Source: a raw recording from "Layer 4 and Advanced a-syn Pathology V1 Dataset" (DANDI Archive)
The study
Alpha-synuclein preformed fibrils, which seed Lewy-like aggregates, were injected into mouse primary visual cortex (V1), and neuronal calcium was imaged there in vivo months later.

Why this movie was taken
It is one of many runs, spontaneous or with visual stimulation, made to follow V1 activity; nobody chose it for its content. It is a spontaneous run in live Scnn1a-Cre:GCaMP8s mouse 1805, 5 months after injection; fibril or control is not stated, nor is whether the mouse was awake. Two-photon GCaMP8s, mainly in layer 4 excitatory neurons, brightens when they fire and does not label aggregates. Left: fluorescence, fixed contrast, gamma 0.8. Right: same field, dF/F above each pixel's 30th percentile in this clip, black 0% to white +74%, extra smoothing, dim pixels damped; fine speckle is noise, embossed edges are motion. The clip is 600 of 3000 raw frames (10 per s), four averaged per frame: 150 frames, 0.4 s apart, 0 to 59.6 s from clip start. Brief events are blurred. Frames were rigidly aligned (up to 3 px); bleaching is uncorrected. Scale is unrecorded; the view may be rotated or mirrored.

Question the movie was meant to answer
What spontaneous calcium activity, if any, do the labelled V1 neurons show, and how is it distributed over cells and time?

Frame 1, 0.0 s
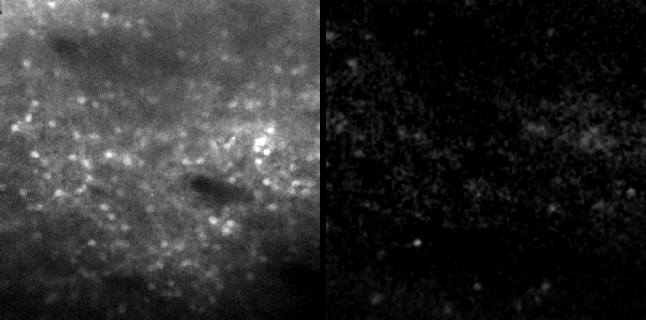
The labelled cells are mainly layer 4 excitatory neurons of mouse V1, the layer that receives much of the thalamic visual input and passes it on to the superficial layers. When such a neuron fires, calcium enters through voltage-gated channels and binds GCaMP8s, which brightens quickly and then fades as calcium is pumped out. This sensor responds strongly even to single spikes [PMC10060165], but averaging over 0.4 s dilutes them, so the transients visible here probably report bursts. With no stimulus, activity would come from recurrent cortical circuits, ongoing thalamic input and brain state. The run asks how that activity is shared among cells; in other work, fibril-seeded alpha-synuclein raised spontaneous activity and synchrony in layer 2/3 of somatosensory cortex [PMC8643497], but this animal's treatment is not given and aggregates are unlabelled.

Dozens of compact somata stand out from a hazy neuropil of dendrites and axons, and the dark elongated gaps are probably blood vessels shading or displacing labelled tissue. Resting brightness also depends on expression and focus, so the brightest cluster need not be the most active. At this moment the network is mostly quiet: one soma below the main band of cells is clearly above its baseline, and a few others are weakly so. A faint, diffuse rise around the bright cluster probably reflects neuropil or out-of-focus activity, not resolved cells.

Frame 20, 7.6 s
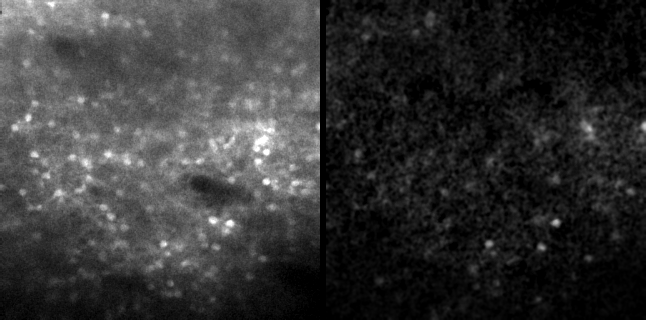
V1's spontaneous activity here is sparse and mostly unsynchronized: small, changing sets of layer 4 neurons fire while most stay near baseline. The soma active at the start fades over about 3 s, as expected when firing stops and calcium is cleared. Near 4 s, two somata in the opposite half of the field from the bright cluster light up; one is gone by 5.2 s and the other is fading. A third, next to the central vessel on the cluster's side, switches on at 4.0 s, peaks at 4.4 s as the strongest transient so far and decays within about a second, like a single burst. By contrast, one soma of the bright group below the central vessel stays raised from 1.2 s onward, strongest near 5.2 s and high again at 7.6 s, so it probably keeps firing at a varying rate. Two other somata in the lower field are active with it now, and part of the bright cluster is newly raised.

The neuropil also fluctuates, rising within 0.4 s at 1.2, 3.2, 6.0–6.4 and 7.6 s and falling again within one or two seconds. The cells keep their sharpness and positions through these swings, so shared synaptic and dendritic activity tied to brain state explains them better than movement does.

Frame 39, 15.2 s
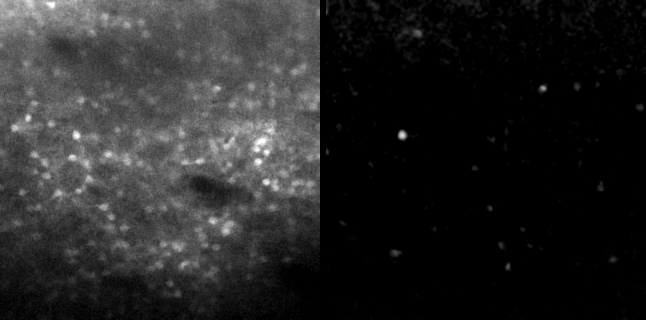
Layer 4 neurons briefly act together, then the brain shifts and changes which cells are in view. At 8.4 s the neuropil rises across the field and several scattered somata are strongly raised with it: one far from the bright cluster and one in the deep part of the field switch on within 0.4 s, while one below the central vessel and the soma already active there climb further. Most have faded by 10.0 s. Such coincidence hints at shared drive, although most neurons do not join. From 9.2 s another group appears below the vessel, and a soma beside the vessel near the field's edge is strongly raised by 9.6 s and gone by 11.2 s.

The tissue is already starting to shift by 9.2 s, and at 10.8–11.2 s the cells blur. When they sharpen again, the fine pattern of somata and neurites differs from before and stays different, so the focal plane has probably moved. The soma raised since 1.2 s now sits dimmer and broader than at rest, which fits lost focus; its earlier activity came while focus was stable. Field-wide fluorescence also falls by about 10–15% near 13.2 and 14.4 s, with a partial recovery between.

A soma above the main band is bright from 11.2 to 12.4 s, then weak but still partly raised at 15.2 s, either firing or newly in focus. By contrast, a soma far from the bright cluster climbs from 12.8 to 15.2 s while others dim, better explained by firing.

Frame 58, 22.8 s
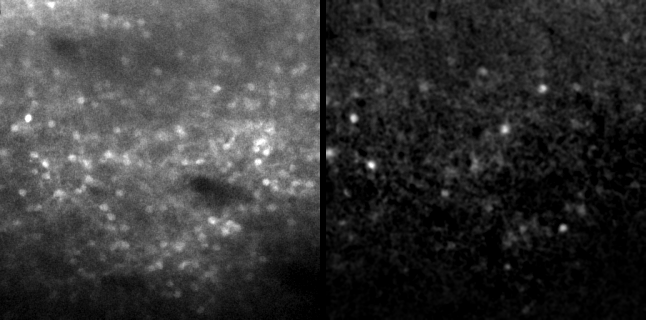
Firing has passed to new layer 4 neurons, though most still stay near baseline, and part of the change in membership comes from the shifted focal plane. The cells' fine pattern still differs from that of the first 9 s, so several somata that look moderately raised for many seconds may simply be better in focus. Peaks on top of that are more convincing as firing. The soma that was climbing at 15.2 s holds to 16.4 s, then fades almost to baseline by 19.2 s, while another in the sparse upper field peaks at 16.4 s. A soma near the first is strong from 18.4 to 22.4 s and lower now; that outlasts a single brief transient, so it probably keeps firing. A third on the same side builds more slowly and peaks near 21.6 s. Around 19.2 s several other scattered somata are moderately raised as the neuropil peaks, perhaps reflecting shared drive, but their maxima are staggered. By 22.8 s a mid-field soma and one below the central vessel have joined.

The field-wide haze rises and falls several times while the fine pattern stays shifted, so the two are separate: the haze most likely follows neuropil activity, and the shift is a change of depth. A mid-field patch stays raised from 17.6 to 21.6 s, consistent with local neuropil or newly focused tissue.

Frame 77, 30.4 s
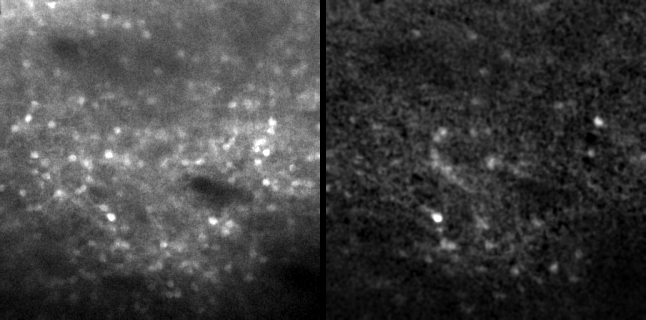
V1 passes through two field-wide surges, after which one layer 4 neuron dominates with sustained firing. From 22.8 s the neuropil climbs to a peak near 23.6 s, about 20% above baseline in the upper field, and falls within about a second; several somata above and within the main band are raised with it. A second surge peaks at 26.4 s, again with several mid-field somata. Their rise over less than a second suggests shared input reaching much of the circuit.

The two active somata far from the bright cluster weaken by 25.2 s and are near baseline by 28.0 s. The original focal plane also returns over about 24–27 s, so the loss of that group is partly a change of view. A soma below the main band, near baseline at 25.2 s, rises through 26.0 s, is strongly raised by 26.4 s and remains so through 30.4 s, with a dip near 28.8 s. GCaMP8s clears quickly after a single burst, so this plateau probably reflects repeated firing that keeps renewing calcium. Two others fire briefly, one above the bright cluster and one in the deep part of the field, peaking near 27.6 and 27.2 s.

A curved mid-field streak appears at 26.8 s and again at 30.4 s in the same place, which favours active neurites over movement. A soma in the bright cluster is raised from 29.6 s; a darkened spot beside it leaves slight displacement possible.

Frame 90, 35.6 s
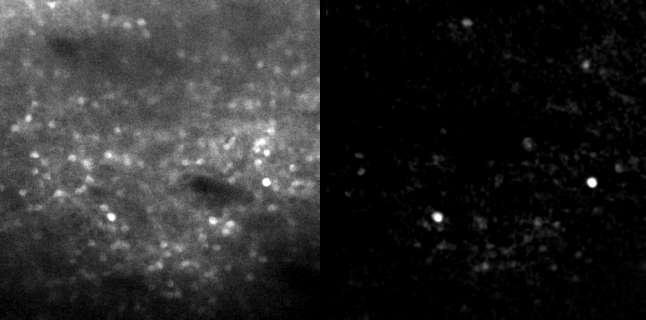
The neuropil makes its largest surge so far, and then a second layer 4 neuron joins the persistently active one. The surge peaks at 33.2 s, strongest in the sparse upper field where it reaches nearly 30% above baseline, and decays over about two seconds; the cells keep their sharpness, so shared synaptic and dendritic activity fits better than movement. Only a few somata peak with it, which suggests input that drives few of these neurons to fire strongly.

The soma below the main band stays raised throughout, with a slight dip at 34.0 s, making more than 9 s of activity, best explained by repeated bursts. The new soma, beside the central vessel on the bright cluster's side, is barely raised at 34.0 s, then climbs steeply to the strongest response in the field by 35.6 s, as expected when a burst adds calcium faster than it is cleared. It brightens while its surroundings dim, so its signal is its own.

Above the bright cluster, a soma switches on by 31.6–32.0 s and wanes by 35.6 s. One below the vessel, weakly raised from about 31.2 s, is strong from 33.2 to 34.0 s and falls by 35.2 s. The raised soma in the bright cluster persists past 31.2 s after its dark neighbour spot vanishes, so firing now looks likelier than displacement.

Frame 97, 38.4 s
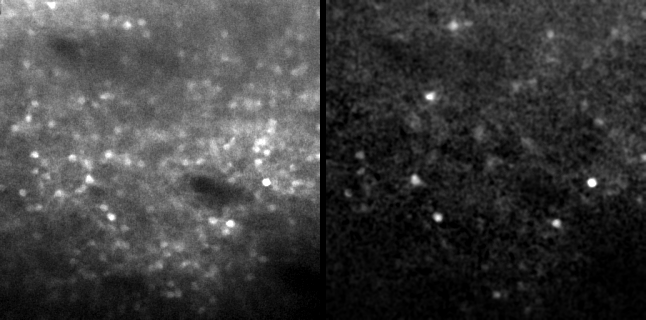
Two layer 4 neurons keep firing while a new scattered group starts up around them. The soma beside the central vessel stays strongly raised throughout, so its steep rise was the start of sustained activity rather than one burst. The soma below the main band has now been active for about 12 s and looks weaker by 38.4 s, probably because its firing has slowed for the moment.

By contrast, a soma far from the bright cluster switches on within one frame at 36.4 s, holds to 36.8 s and is weak by 37.6 s, as expected for a short burst. At 38.4 s three widely separated somata are clearly raised: one above the main band, one far from the bright cluster and one below the vessel. The first two climb together from 38.0 s, which hints at shared drive, whereas the one below the vessel had been partly raised since 36.0 s and only strengthens with them. The neuropil also surges from 38.0 s, mostly in the upper field. The cells' fine pattern does not change, so movement is an unlikely cause; common input to somata and neuropil remains possible.

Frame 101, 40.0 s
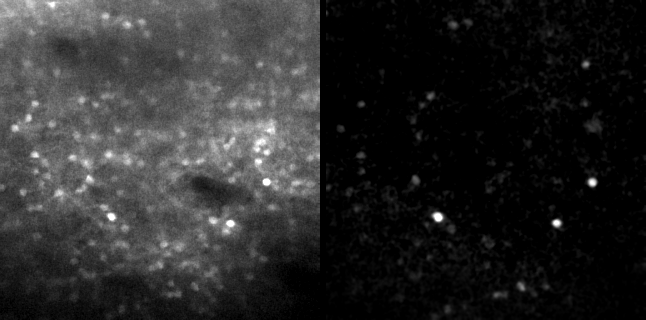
Three layer 4 neurons now carry most of the activity, as the scattered group proves short-lived. The soma below the main band, active since about 26 s, sinks to a low near 38.8 s and is back among the strongest responses by 39.6–40.0 s, so renewed bursts probably topped up its calcium after a brief pause. The soma beside the central vessel stays strongly raised throughout, while the one below the vessel climbs through 39.2 s to match it by 40.0 s.

The two somata that rose alongside it at 38.4 s fade first, one mostly by 38.8 s and the other by 39.2 s, so any shared drive was brief or answered very differently. Above the bright cluster, another soma peaks at 39.2 s and decays through 40.0 s, like a single short burst. The neuropil haze falls away meanwhile, probably from reduced input since the cells stay sharp and in place, yet the three neurons stay bright, so their signals are not haze contamination.

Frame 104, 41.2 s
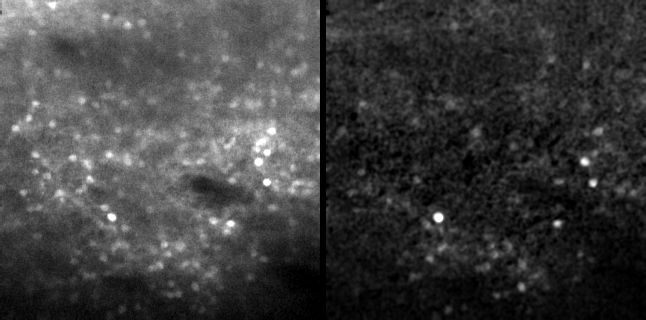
A neuron at the lower edge of the bright cluster joins the active set with a fast burst, while two of the three sustained neurons lose calcium. The new soma is near baseline at 40.0 s, clearly raised by 40.4 s and among the strongest responses at 40.8 s, then slightly weaker at 41.2 s, so its firing has probably slowed or stopped. At its peak a faint thin line runs from the soma, perhaps a dendrite sharing the calcium rise, though one frame cannot exclude movement.

The soma beside the central vessel and the one below the vessel hold near their maximum at 40.4 s and decline almost in parallel by 41.2 s, so their firing may be tapering together. The soma below the main band stays strongest, now active for about 15 s. The neuropil surges across the field as these two fade, so it does not track their firing, and their decline is not a dimming of the whole tissue.

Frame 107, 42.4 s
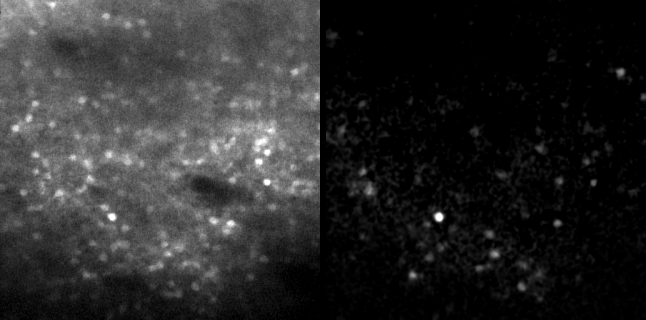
Layer 4 activity narrows to one dominant neuron as calcium clears from the others. The burst at the lower edge of the bright cluster fades stepwise to a weak remnant by 42.4 s, supporting a single brief burst. The soma beside the central vessel also fades over about a second, and the one below the vessel weakens with it but levels off still partly raised, so firing has probably slowed sharply in both without necessarily stopping. The soma below the main band stays strongly raised, now for about 16 s, showing that its sustained firing does not depend on theirs.

A soma beyond the upper side of the bright cluster rises from 41.6 s and holds through 42.4 s. Two among the lower somata become clearer by 42.4 s, but all remain modest. The haze collapses at the same time, most completely in the upper field. Cells elsewhere keep their sharpness, so a fall in neuropil activity is likelier than a depth shift, and the contrast it leaves helps the modest somata stand out.

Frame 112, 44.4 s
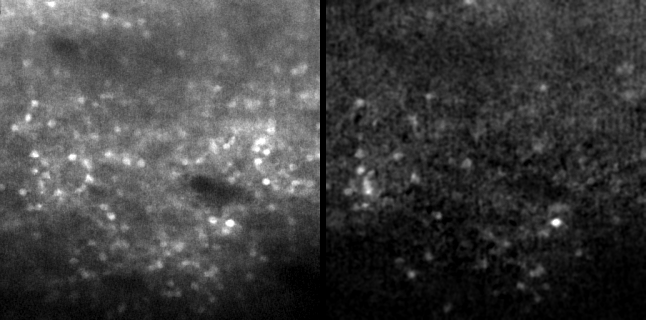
The longest-active layer 4 neuron loses much of its calcium, and another takes over as the strongest. The soma below the main band stays high through 43.2 s, then drops to roughly a third of its peak by 44.4 s. After about 17 s of elevated calcium its firing has probably paused or slowed sharply, letting clearance dominate; the fall takes about a second, so its calcium is removed promptly. The decline continues while the haze returns, so it is not simply a background change.

At 43.2 s many somata are modestly raised at once, several of them among the lower cells and most beginning before or at that moment, so the layer is briefly more broadly active than its few strong cells suggest. The soma below the central vessel, the sustained one that had weakened, is still slightly raised at 44.0 s and the brightest response by 44.4 s. Such an abrupt, compact rise fits a renewed burst.

The soma beyond the bright cluster holds until 43.6 s, then fades. In the group far from that cluster, an elongated raised patch strengthens at 44.4 s by more than its surroundings do, so local neuropil or overlapping cells contribute. The haze collapses at 43.6 s and rebounds almost field-wide while the cells stay in focus, pointing to neuropil activity.

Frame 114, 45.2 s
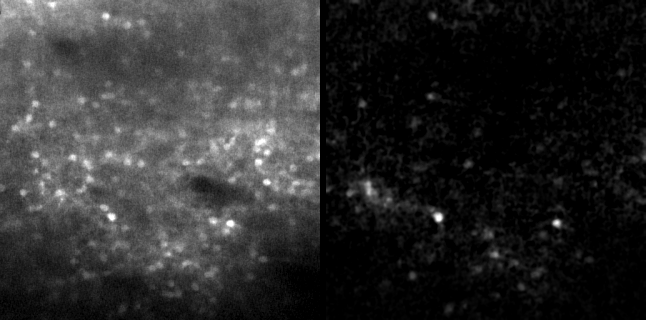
Two layer 4 neurons now dominate, one rising as the other holds. The long-active soma below the main band, down to about a third of its peak at 44.4 s, is clearly raised at 44.8 s and the strongest response in the field by 45.2 s. It occupies exactly the same place as before, so its drop was a pause and new bursts are reloading its calcium. The soma below the central vessel stays high through 45.2 s; its slight loss matches the fall of the haze around it, so it has probably kept most of its calcium.

In the group far from the bright cluster, the raised patch is strongest at 44.8 s and then weakens, looking more diffuse and reaching toward the reactivated soma, while small neighbouring spots fade. That it stays brighter than its surroundings makes local neuropil or overlapping cells likelier than a brief displacement. The haze collapses by 45.2 s, most completely in the upper field, probably from reduced neuropil activity since the cells stay sharp; the long-active soma brightens against that fall, supporting genuine firing.

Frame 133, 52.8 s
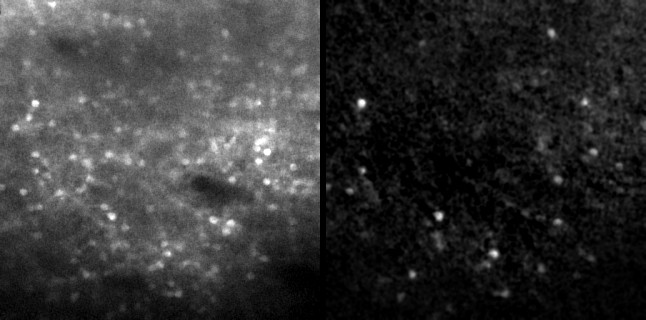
Layer 4 activity spreads from two dominant neurons to a larger, scattered set, with individual cells still following their own schedules. The soma below the main band stays strongly raised to 50.4 s apart from a dip near 46.4 s, falls to less than half by 51.6 s and recovers at 52.8 s, so it probably fires in long episodes broken by pauses. The soma below the central vessel declines slowly, is nearly quiet by 49.6 s and is strong again from 50.8 to 52.0 s, fitting a short renewed burst.

The cell far from the bright cluster, raised at 46.4 s, peaks near 47.2 s, weakens and then rebuilds to the strongest response by 52.8 s. A soma in the lower field is strong near 47.2 s and again from 52.4 s. Another in the sparse upper field and one above the bright cluster rise from 50.4 s; several more join by 52.8 s, perhaps through shared drive.

The diffuse patch nearly vanishes at 46.4 s and returns with the haze, but brightens far more than its surroundings, and around 47.6 s a faint band links it to the long-active soma. With the cells in steady focus, active neurites or overlapping cells explain it better than movement. At 50.4 s the haze rises in the upper field while the main band falls, grading smoothly between them over about a third of the field. That fits neuropil of two zones swinging separately.

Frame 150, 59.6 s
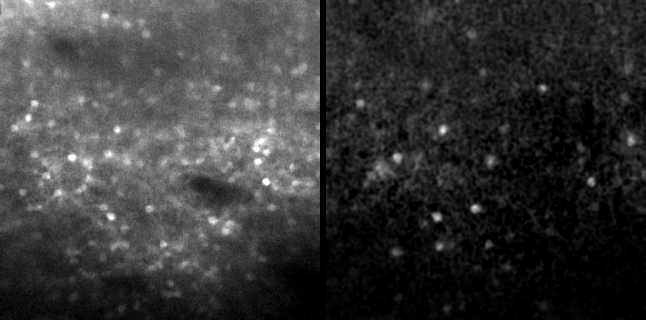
Layer 4 activity contracts to one persistent neuron, then a new scattered set switches on almost together. The soma far from the bright cluster that dominated at 52.8 s is weak by 54.4 s and lost by 55.2 s, fires again briefly at 56.8 s and is modestly raised at 59.6 s. The long-active soma below the main band strengthens by 54.4 s and stays high through 58.4 s even as the haze almost vanishes near 55 s, then weakens. This again fits long firing episodes.

Its immediate neighbour is raised from 56.8 to 58.4 s, strongest at 57.2 s. At 57.6 s three well-separated somata, one in mid-field, one above the main band and one just below the long-active cell, go from baseline to strong within 0.4 s, the clearest near-simultaneous onset of individual cells here. The haze barely changes then, so shared input to these cells is possible and a background change is not the cause; they decay differently afterwards. Two other mid-field somata build up by 59.6 s, joined by others including the one beside the central vessel, as the haze rebounds.

At 58.4 s the haze is lower in the upper field than in the main band, with a gradual transition, as expected if neuropil in the two zones varies separately. Across this minute, firing stayed sparse and mostly staggered, with occasional small groups starting together but no clear network-wide burst.

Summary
Layer 4 excitatory neurons in V1 receive thalamic and recurrent cortical input. When they fire, calcium enters faster than it is cleared and GCaMP8s brightens. Over this minute, activity was sparse and passed between changing sets of cells. Early transients were mostly brief, with one small group active together at 8.4 s. The brain then shifted in depth, blurring the cells at 10.8–11.2 s and leaving a different focal plane until about 25 s, so part of the longer-lasting activity in that period reflects which cells were in focus. From 26 s, in the restored plane, a soma below the main band stayed raised for about 17 s, dropped to about a third by 44.4 s and resumed by 45.2 s. It dipped again near 51.6 s, was high through 58.4 s and remained raised at 59.6 s. Two neurons near the central vessel joined it; all three dominated at 40.0 s, then the other two faded by 42.4 s. The one below the vessel fired again at 44.4 s. Three scattered somata switched on almost together at 57.6 s. The neuropil surged repeatedly, most strongly at 23.6 and 33.2 s, within a second and without loss of focus, probably reflecting shared synaptic and dendritic activity.

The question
The movie answers much of it. Labelled neurons are clearly active without a stimulus: compact somata brighten strongly while their surroundings stay dark, best at 35.6 and 40.0 s. Activity is uneven: among about 90 cells that were active at some point, the typical one was clearly raised for about 7% of the minute and the two most active for about half of it. It is scattered across the field, mostly staggered, with no clear network-wide burst; small groups start together somewhat more often than independent cells would, as at 36.4 and 57.6 s. The neuropil is far more coherent than the somata, as reported in layer 2/3 of V1 [PMC5519560], and its surges do not predict when somata switch on. Weak, lasting spots between about 11 and 25 s remain uncertain because the focal plane had moved. Averaging hides fast synchrony, and one minute cannot establish each cell's usual rate. Nothing here can be attributed to alpha-synuclein, because treatment is unstated and aggregates are unlabelled.

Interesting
1. One neuron kept calcium high for many seconds with pauses (26–59.6 s). This could mean persistent drive or raised excitability. Slow calcium clearance is less likely, since its signal fell by more than half in just over a second at 43.2–44.4 s. I am confident of the long elevation and unsure of its cause. Simultaneous electrophysiology would show the firing itself; comparing fibril and control mice, with later aggregate staining of the same cells, would test any link to pathology.

2. A small subset may do most of the firing: ten of the roughly 90 cells account for about a third of the active time, and some return, such as a soma above the main band raised near 12, 18 and 23 s and again from 57.6 s, although its earlier episodes fall in the shifted focal plane. I am moderately sure. Tracking cells across all 3000 frames and across sessions, with motion correction, would test it.

3. The neuropil surges by up to about 20% field-wide, sometimes mainly in the upper, soma-poor field, while few somata follow. Afferent or dendritic activity tied to arousal is a likely cause, because the cells stay sharp and in place; fluctuating illumination would not produce such regional differences. I have moderate confidence. Pupil and running records and an activity-independent reference fluorophore would separate brain state from any residual movement.

